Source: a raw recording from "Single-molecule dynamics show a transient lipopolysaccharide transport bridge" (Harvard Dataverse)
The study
The authors label one subunit at a time (LptA, B, C, D or E) of the machine that carries LPS from the inner to the outer membrane and film it in bacteria, inferred to be live Escherichia coli. Some recordings track movement; others, like this one, measure how long spots last.

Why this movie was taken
It is one of several lifetime recordings of labelled LptC, the inner-membrane-anchored subunit, in untreated cells. Grey spots are LptC (tag and dye unknown); cell outlines are not shown. TIRF lights only the cell side next to the coverslip. Single panel, no stimulus. Exposure 500 ms with dark gaps; the file name suggests 500 ms off, but timestamps give 0.82 s per frame. These are the first 150 of 295 frames, 0 to 121.6 s of 240 s. A spot-rich 30.7 µm crop, enlarged 2x (0.080 µm per pixel), lightly smoothed, static background subtracted, fixed contrast; the brightest objects saturate. No bleach or drift correction. Spots can also vanish by bleaching, blinking or leaving the lit zone; some may be dye on the glass. Brightness and spot counts cannot be compared between movies.

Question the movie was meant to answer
How long do individual LptC spots remain visible in untreated cells?

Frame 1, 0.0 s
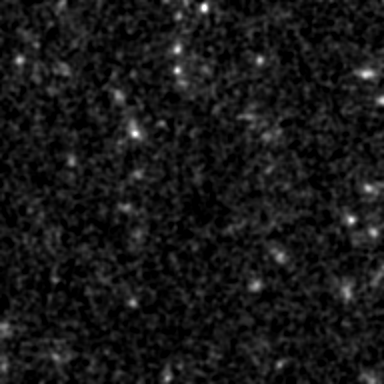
LptC is a small protein held in the inner membrane by a single helix, with a periplasmic domain that passes LPS outward. Structural and biochemical work shows that the ATP-driven LptB2FG complex pulls LPS from the inner membrane and pushes it through LptC and LptA to LptDE in the outer membrane, each domain stacking on the next to form a bridge across the periplasm. An LptC molecule in a complete bridge should be tethered to the outer membrane, where proteins barely move, whereas one outside a bridge should be able to diffuse along the inner membrane. Each 500 ms exposure therefore favours slow molecules, because a freely diffusing one spreads its light over much of the cell. How long a spot persists may report how long LptC stays held, provided dye loss is accounted for.

At the start, about two dozen LptC signals stand out, sparse enough to follow mostly one by one. Several are compact, as expected of molecules that hardly moved during the exposure and are probably tethered, though dye stuck to glass would look the same. Others are elongated or hazy, perhaps from LptC moving within a cell or from close neighbours. One frame cannot separate these, nor show any lifetime.

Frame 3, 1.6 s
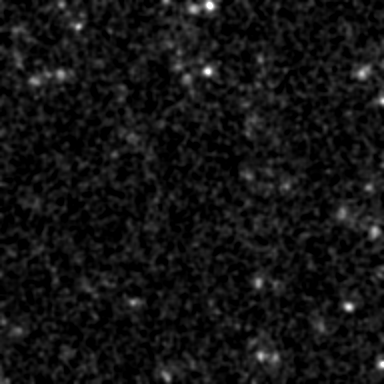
LptC appears to be a mixed population, with some molecules held in place and others turning over within a second or two. Several spots keep nearly the same position through all three exposures. At textbook inner-membrane diffusion rates, a free LptC would leave such a spot in well under one exposure, so these are probably tethered, or else dye on the glass.

Elsewhere, a bright compact signal appears by 0.8 s where there was only faint haze, and stays put at 1.6 s, as expected if a wandering LptC were captured into a bridge; a dye recovering from a dark state would look the same. The brightest signal in the upper-left part of the field dims by 0.8 s and is nearly gone at 1.6 s, through release, bleaching or loss of one of several molecules. An elongated signal at lower right gives way to a compact one about 1 µm along its long axis, perhaps LptC moving and then being held, or a different molecule. One spot at the right edge dims and returns, so a single dim frame need not mean release.

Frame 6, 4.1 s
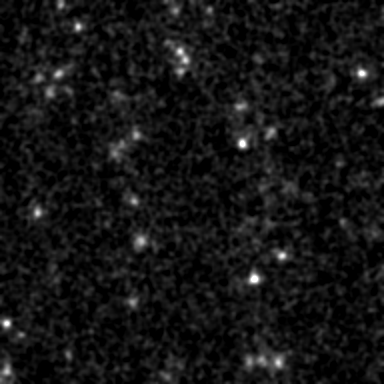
LptC continues to turn over quickly at some sites while holding at others, so spot lifetimes already span at least a several-fold range. Three molecules (upper right, upper left and lower left-centre) stay within about a spot width through all four exposures, as expected of LptC tethered in a bridge, though dye on glass remains possible. Others are brief: the bright signals at upper centre and lower right are gone by 2.4 s, and another near the right edge flares at 2.4 s and is absent at 3.3 s.

New signals offset these losses. One right of centre appears at 3.3 s and holds at 4.1 s, probably by capture of a mobile LptC, though dye recovery would also fit. A lower-centre spot fades at 3.3 s, then returns about 0.3 µm from its earlier position: blinking, brief release or replacement. Short rows of spots at upper centre and bottom could be several LptC in one cell, or one molecule pausing at successive places within an exposure.

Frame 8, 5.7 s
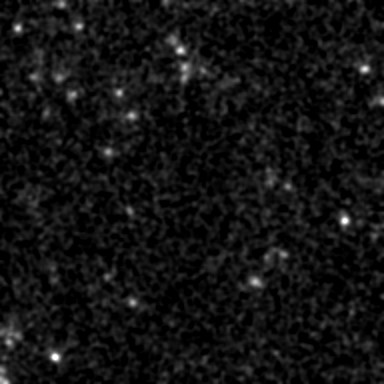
LptC keeps switching between blurred and compact states, and one molecule read as tethered has now moved. The long-lived upper-right molecule holds until 4.9 s, then lies about 0.4 µm away at 5.7 s, while those at upper left and lower left-centre stay put. Stage drift would have moved them all, and dye fixed to glass could not move, so this is probably LptC creeping or re-binding, or a second molecule replacing it.

At left-centre, a hazy streak condenses into a bright compact signal at 4.9 s, then dims and shifts slightly: a mobile LptC held only briefly would look like this. Near the right edge, a compact molecule brightens at 4.9 s and holds at 5.7 s, probably by capture, though dye recovery also fits.

The bright signal right of centre is gone by 4.9 s. The bottom row vanishes almost entirely in one frame, which favours one or two mobile molecules over several independently tethered ones. The upper-centre group persists while changing shape, with one spot staying fixed, suggesting several LptC there.

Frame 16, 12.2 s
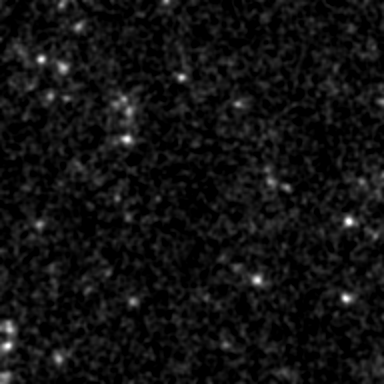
LptC divides more clearly into rare long holds and frequent brief ones. The lower left-centre molecule and one at upper left stay put in every frame to 12.2 s, the former since the start and the latter since 1.6 s, so both are probably tethered in bridges, though dye on glass fits too.

Other sites lose and regain LptC, so a lit position need not be one molecule's uninterrupted stay. The upper-right signal lies about 0.8 µm away at 6.5 s, is back at 9.0 s, then is gone by 11.4 s, suggesting movement and re-binding or two molecules. The lower-left signal disappears by 9.8 s and returns slightly displaced at 12.2 s, through blinking or recapture. A right-edge site blurs, then flares at 9.0 s: firmer holding or a second LptC.

In the left-centre area, compact signals fade almost completely by 9.0 s, and others form by 9.8 s. The lower one reappears about 1.3 µm away at 12.2 s, too far for a stationary tether, so LptC moved or was replaced.

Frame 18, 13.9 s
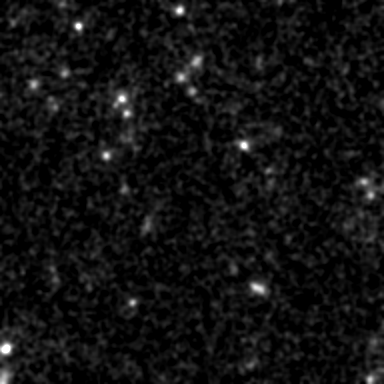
LptC keeps a few long holds while most sites turn over, and some bright signals now move slowly enough to follow between exposures. The lower left-centre molecule still has not shifted, extending its stay to about 14 s; an upper-centre one also holds through all three frames, dimming at 13.9 s as two further signals appear within 2 µm of it, perhaps LptC in the same cell.

Below and right of centre, a compact signal shifts about 0.4 µm by 13.1 s, brightens, then stretches at 13.9 s: LptC creeping with a slow complex, or two neighbouring molecules. A lower-left signal shifts about 0.7 µm and is then lost. At left-centre, hazy LptC condenses into two compact spots that persist, while a bright signal just below blurs to haze, suggesting local capture and release.

Two bright right-hand signals vanish by 13.1 s; another, right of centre, lasts one exposure. Release, bleaching or blinking could each explain these losses.

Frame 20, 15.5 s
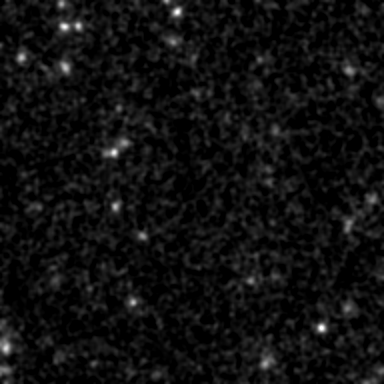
LptC loses many compact signals at once here while the same few molecules hold. The lower left-centre molecule (now about 15 s) and the upper-left one (about 14 s) remain fixed, and neither dims much at 14.7 s, so a brief loss of focus is unlikely to explain the other losses.

The clearest hint of release is right of centre, where a bright compact LptC smears into a streak at the same site at 14.7 s and is gone by 15.5 s. Bleaching alone should not stretch a spot, so this was probably LptC coming loose and moving within the exposure. The creeping signal below it likewise fades and breaks up.

The two compact left-centre spots last only until 13.9 s; below them, a signal blurs, then sharpens about 0.6 µm away, suggesting release and recapture within one cell. The upper-centre trio mostly disperses. A bright compact LptC appears at lower right at 15.5 s, by capture or dye recovery.

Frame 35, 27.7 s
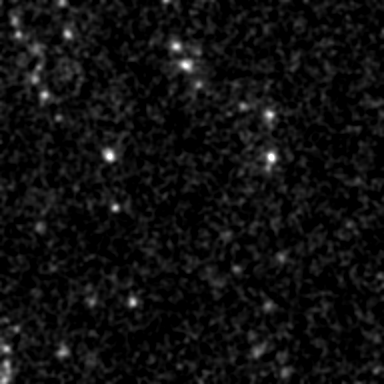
LptC now spans holds from under two seconds to nearly half a minute, and most sites refill as fast as they empty. At upper left, the LptC held since 1.6 s keeps its place until 18.0 s, a stay of about 16 s. A signal of similar brightness then lies about 0.6 µm away at 18.8 s, dims, and is gone by 20.4 s. A dye that bleached could not reappear nearby, so release fits better than bleaching, although a second molecule could have taken over.

Near the right edge, LptC sits at one site from 18.8 to 23.7 s and is gone by 24.5 s, a stay of about 5 s ended by release or bleaching. At left-centre, compact signals at 21.2, 23.7 and 26.1 s alternate with dim or nearly dark exposures and shift by up to 0.7 µm, suggesting successive brief captures rather than one slow complex.

Right of centre, a site is lit at 19.6 and 21.2 s, empty at 23.7 s and relit within 0.4 µm at 26.1 s, by blinking, return or replacement. The upper-centre row rearranges repeatedly, so several LptC there are probably mobile. The lower left-centre molecule has not shifted in nearly 28 s: a very stable bridge or dye on the glass. Fresh signals suggest that a mobile or dark-state pool remains.

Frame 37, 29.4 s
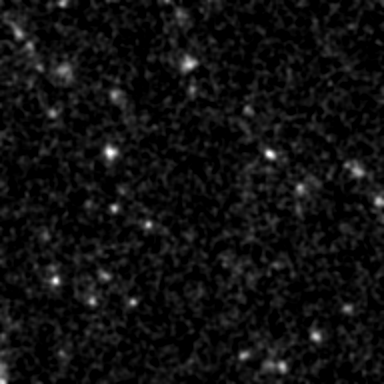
LptC gains what looks like a new long hold here, by an abrupt switch-on. At lower left, about 6.5 µm from the lower left-centre molecule, a bright compact signal is present at 29.4 s where none was visible at 28.6 s. A weak signal lay in exactly that place until about 24 s, so the same spot has been occupied before. Because no wandering LptC is seen to arrive, dye recovery at a fixed site fits at least as well as capture.

The lower left-centre molecule stays fixed, extending its hold to about 29 s at unchanged average brightness. At left-centre, the bright LptC nearly fades at 28.6 s and recovers within about 0.3 µm at 29.4 s. Blinking or brief loosening could do this, so counting one dim frame as release would shorten its apparent lifetime.

Right of centre, a bright LptC persists through all three exposures. The upper-centre signal sharpens at 28.6 s, then broadens at the same site, suggesting tighter and then looser holding, or a neighbour joining. Near the right edge, a faint streak becomes a brighter patch at 29.4 s, possibly LptC slowing before capture. Several signals also appear at lower right, by capture or dye recovery.

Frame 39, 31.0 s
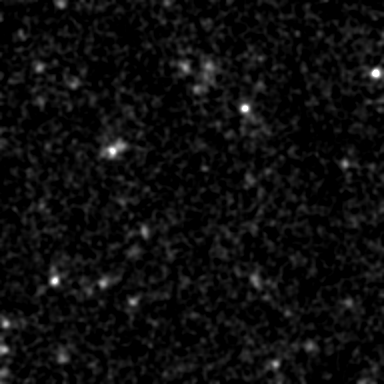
LptC shows its clearest hints of capture so far, while several recent holds end. In the upper-right area, a faint signal becomes bright and compact at 30.2 s about 0.3 µm away and has not moved by 31.0 s, as expected of a mobile LptC locking into a bridge; dye recovery also fits. The patch near the right edge that seemed to be slowing does tighten into a compact spot at 30.2 s, supporting that reading, but dims by 31.0 s, so any capture was weak or brief. At the edge above it, one LptC site is bright at 30.2 s and another, over 2 µm away, at 31.0 s. They belong to separate groups of signals, so these are probably two molecules in different cells rather than one that travelled.

The long-lived left-centre signal brightens, then gains a side arm, suggesting a second LptC beside it. The upper-centre patch splits into three dimmer signals, consistent with several molecules. The bright LptC right of centre vanishes within one frame, by release or bleaching. The lower left-centre molecule stays fixed, now for about 31 s, and so does the signal that switched on at lower left at 29.4 s.

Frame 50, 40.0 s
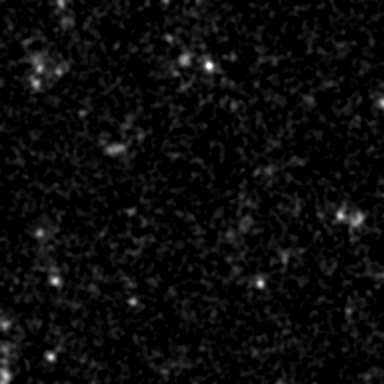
LptC keeps returning to a few preferred places while its longest holds continue. At left-centre, the bright signal with the side arm breaks up by 32.6 s, reforms at 35.9 s, fades almost completely by 38.4 s and is back within about 0.3 µm at 40.0 s. A right-hand site is lit at 34.3 s, empty at 35.9 s, lit at 36.7 s, empty at 38.4 s, then holds a close pair. Blinking could produce this, but outer-membrane proteins are immobile and LptD sits in clusters in other work (PMC11912417), so a fixed docking partner could also recapture mobile LptC.

The upper-centre group condenses into compact spots at 35.9 s, stretches into a streak at 36.7 s, then nearly disappears before two spots return, favouring several mobile LptC. At upper left, one LptC stays put from 35.9 s while neighbours gather around it.

The lower left-centre molecule, now at about 40 s, and the one lit since 29.4 s at lower left never shift. No other bright LptC has yet appeared within about 1.5 µm of either, whereas busy regions have had many. A cell should show more than one molecule, so adhered dye is now the likelier reading.

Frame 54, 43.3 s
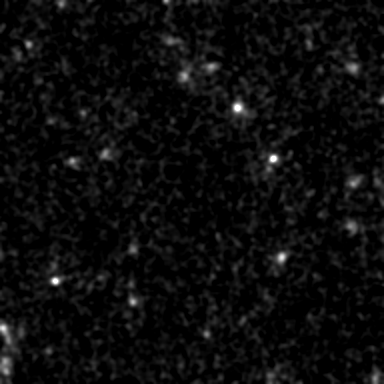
LptC gives a capture-like sequence right of centre, though a weaker one than a smooth sharpening would be. The site is nearly empty at 40.8 s, when two weak spots lie close by: one sits on a dim signal that persists unmoved, and the other, very faint, is about 0.4 µm away. One compact signal of intermediate brightness stands there at 41.6 s, is fully bright at 42.4 s and stays within about 0.2 µm through 43.3 s. A mobile molecule settling into a bridge would look like this, but so would a dye switching on partway through one exposure. A companion about 2 µm away lasts one exposure. Above it, another site is dim, empty, dim, then bright within roughly 0.3 µm, by blinking or repeated weak capture before a firmer hold.

The right-hand pair sharpens at 40.8 s, then only one site stays lit at 41.6 s and mainly the other at 42.4 s. Two LptC blinking or rebinding independently would explain this, as would hopping between docking sites.

At left-centre, the streak tightens for two exposures, then weakens. The upper-left gathering disperses, ending the hold noted there, while both long-lived fixed molecules remain.

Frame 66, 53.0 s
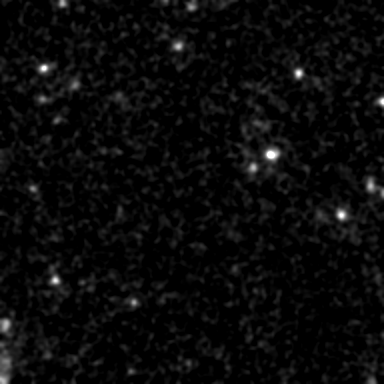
LptC empties and refills its docking places over these ten seconds, while the slowest-changing molecules stay put. Right of centre, three compact signals end in quick succession: two are gone by 44.9 s and the uppermost by 46.5 s, so the capture-like holds there were brief, unless the dyes went dark. Only weak or hazy LptC is seen there until a very bright signal appears within one exposure at 52.2 s, about 0.4 µm from a former site, and is unmoved at 53.0 s. Recapture at a fixed partner would fit, as would dye recovery or two overlapping molecules.

Two further sites look like mobile LptC settling. At upper left, haze becomes a compact spot by 51.4 s that has not moved at 53.0 s; at right, a weak spot brightens in place. The upper-centre group stretches into a chain about 3 µm long, roughly a cell's length, then leaves one compact LptC, favouring mobile molecules within one cell.

A site at the right edge flickers but is lit in most exposures, as it has been since the start, so several LptC may share it. Both long-lived signals remain fixed at undiminished brightness at 53 s, still without bright neighbours, which favours adhered dye.

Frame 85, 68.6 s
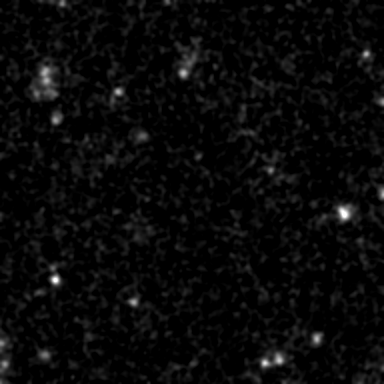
One LptC stays put long enough to give a well-bounded intermediate hold. The very bright right-of-centre signal, first lit at 52.2 s, keeps the same position to 67.7 s, then is gone by 68.6 s. This fits an LptC tethered in a bridge for about 15 s. Its loss without an earlier dimming step favours a single molecule over the overlapping pair suggested earlier, although saturation could hide a step; release and bleaching remain indistinguishable.

At lower left, one LptC holds from 54.7 to 58.0 s, dims sharply at 58.8 s, and from 59.6 to 64.5 s a signal about 30% dimmer sits roughly 0.3 µm away. The change of brightness with place suggests a second molecule taking over, though creeping to a less brightly lit spot is possible. The right-hand site empties by 57.9 s, flashes at 61.2 s, glows weakly at 63.7 s and is bright again by 66.1 s within about 0.3 µm, through recapture or long dark states.

Upper-left LptC passes from pair to bright spot to chain, almost fades, then fills a patch about 3 µm long, suggesting several mobile molecules. Both long-lived fixed signals persist to 68.6 s, adhered dye being likelier than bridges.

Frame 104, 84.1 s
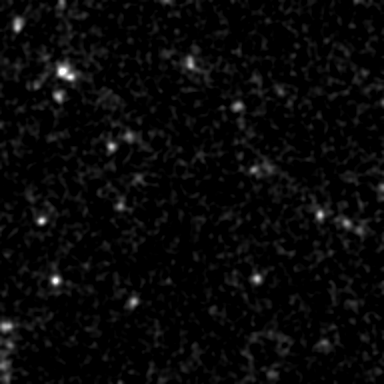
LptC shows several new intermediate holds here, the most informative at upper left. There, one molecule stays within a fraction of a spot width from 75.1 to about 84 s while at least three neighbours gather around it by 79.2 s and mostly vanish by 81.6 s. Focus or cell movement would have affected them all, so tethered and mobile LptC probably coexist in one cell or in close neighbours.

At right, the very bright LptC fades by 71.0 s, as a steady signal emerges just under 2 µm away and stays put through 84.1 s, about 14 s. No other bright LptC has ever appeared within 1.5 µm of this second signal, so it may be dye or LptC stuck outside a cell rather than the first molecule captured by another bridge. At left-centre, one LptC keeps its place from 78.3 to 84.1 s, while a companion about 1.5 µm away creeps by roughly 0.4 µm between 82 and 84 s.

A site below and right of centre is lit at 73.4 s, dark from 76.7 s and relit by 84.1 s, by recapture or dye recovery. Both longest-lived fixed signals persist to 84 s without bright neighbours, as adhered dye would.

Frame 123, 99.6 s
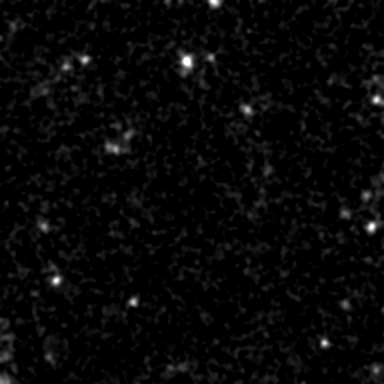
LptC abandons one left-centre region for several seconds, then reoccupies it. Two neighbouring signals persist to 86.5 s and are gone by 89.0 s; weak LptC shows there at 93.0 and 93.8 s and is absent again at 94.7 s. A compact one appears about 0.7 µm away at 97.1 s, and by 99.6 s a hazy pair lies within roughly 0.3 µm of both former positions. Repeated docking of mobile LptC in one cell would fit, though dye recovery cannot be excluded.

The right-hand hold ends between 87.3 and 88.1 s, after about 17 s, and the upper-left hold is also lost. At lower right, a dim signal that has stayed in one place since 73.4 s becomes about 2.5 times brighter in a single exposure at 93.8 s without moving, and holds to 99.6 s. An LptC captured from a mobile pool should arrive from elsewhere, so a change in the dye, or a second molecule at the same point, fits better. Two right-edge molecules hold from 97.1 to 99.6 s.

Both longest-lived signals remain fixed at 99.6 s. If they carry the same dye under the same illumination, bleaching alone poorly explains the many losses within seconds, leaving release, movement or blinking. Counted as LptC, however, they would probably lengthen the tail of lifetimes falsely.

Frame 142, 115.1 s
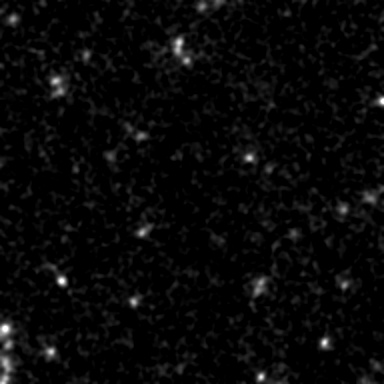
One of the two longest-lived LptC signals finally moves, in a single jump. The molecule about 6.5 µm from the lower left-centre one holds to 109.3 s, lies about 0.5 µm away at 110.2 s and stays there through 115.1 s at the same brightness, so one emitter probably relocated rather than being replaced. The other long-lived signal does not shift, ruling out stage drift. The jump does not place it in a cell: no other bright LptC has appeared within about 3 µm of it, and the mobile signals seen nearby belong to a separate rod-shaped group. Loosely adhered dye slipping, or a particle shifting, fits as well as a moving bridge. The lower left-centre molecule is unchanged.

The lower-right hold reaches about 21 s since it brightened, its partial dip at 110.2 s perhaps a short blink. Right of centre, one site is lit at 104.5 and 107.7 s and dark at 110.2 and 112.6 s, but two LptC signals light within about 1.2 µm of it at 111.0 s and the site is relit by 115.1 s, as mobile molecules in one cell would do. The right-edge cluster of 102.0 s is mostly lost by 104.5 s, while the upper-left and upper-centre groups keep rearranging.

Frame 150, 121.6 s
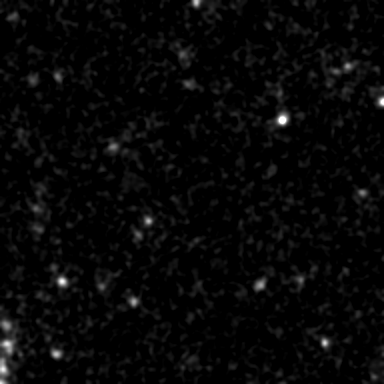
LptC ends this excerpt as a few unfinished holds among molecules held for only seconds. The lower left-centre signal has not moved in about 122 s, and the long-lived one that jumped near 110 s has kept its new place for 11 s, so that move was no momentary wobble. The first was lit at the start and the second since 29.4 s; both remain lit, so their full durations are unknown. Neither has had a bright LptC neighbour, so both are more likely adhered dye than bridges. The lower-right hold, lit dimly from 73.4 s and brightly from 93.8 s, now reaches about 28 s in its bright state, with capture and a dye change still both possible.

At upper left, LptC almost vanishes at 117.5 s, returns at 118.3 s, brightens while shifting about 0.5 µm, then weakens: mobile molecules pausing within a cell would fit. A hazy pair below it likewise sharpens and blurs.

Right of centre, a site goes dark at 118.3 s, relights within about 0.3 µm and is lost by 121.6 s. A much brighter LptC appears over 4 µm away at 120.0 s, before that loss, so it is a different molecule. It stays put to the end, but without haze beforehand, capture and dye recovery fit equally.

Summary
In the established model, LptB2FG uses ATP to push LPS through LptC and LptA to LptDE, and a complete bridge should tether LptC to slow outer-membrane proteins. Here LptC behaved as a mixture. Most signals lasted one or two exposures, blurring, shifting or vanishing. At 14.7 s one smeared before disappearing, suggesting release; an upper-left hold from 1.6 to 18.0 s ended with a signal 0.6 µm away, also suggesting release. Captures were less clear: at 40.8 to 43.3 s a signal built up over two exposures, as settling or dye switch-on would. The best-bounded bright hold, right of centre, lasted about 15 s (52.2 to 67.7 s). Taken together, the bright LptC positions trace rod shapes, presumably the cells. The two longest signals, at lower left-centre (all 122 s) and lower left (bright from 29.4 s), lie outside these rods, so adhered dye is likelier than a bridge. Bright signals kept appearing at a nearly constant rate while the diffuse glow fell by half, so LptC was replenished by capture or dye recovery as some of the glow bleached.

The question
The movie answers this partly. Of about 650 episodes of bright LptC, followed in every frame and linked within 0.3 µm, roughly 70% lasted one or two exposures and about 93% no more than five, near 4 s. These numbers depend on the brightness cut-off, and dim frames split some stays. About a dozen exceeded 9 s, including the two probable dye signals. Rapid losses show at 13.1 to 15.5 s and 43.3 to 46.5 s, intermediate holds at 1.6 to 18.0 s and 52.2 to 67.7 s. This is visible time, not a bound lifetime: release, bleaching, blinking and leaving the lit zone look alike, and long holds are cut off. Signals off the cells should be removed first, because they make up most of the long tail; a bleaching control and the remaining frames are also needed.

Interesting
LptC signals return to the same places. One right-of-centre site is lit at 27.7 to 29.4, 33.5 to 34.3, 41.6 to 44.1, 52.2 to 67.7 and 72.6 to 73.4 s, within about 0.4 µm. Outer-membrane proteins are immobile and LptD is clustered in other work (PMC11912417), so LptDE could act as a recurrent docking site. Recurrence is clear, its cause uncertain. Two-colour imaging with labelled LptD, and blink statistics from fixed cells, would test this.

Long persistence here may mark what is not in a cell. The lower-left signal switched on in one exposure, kept its brightness for 80 s, jumped about 0.5 µm near 110 s and had no bright LptC neighbour within 3 µm. In another recording of labelled LptC that shows cell bodies, most signals lie on or beside cells, yet some of the most persistent sites lie more than 1 µm away. I am fairly sure these two are outside the mapped cells, less sure what they are. Cell outlines, and unlabelled cells with dye, would tell.

Held and changing signals sat within about a cell length at upper left (75.1 to 84 s), so bridged and mobile LptC may coexist in one cell. Standing still need not mean a bridge, since the inner-membrane protein TonB is also confined, to about 0.27 µm (PMC5147803). Membrane staining, plus an LptC mutant unable to bind LptA, would test whether long holds need a bridge.

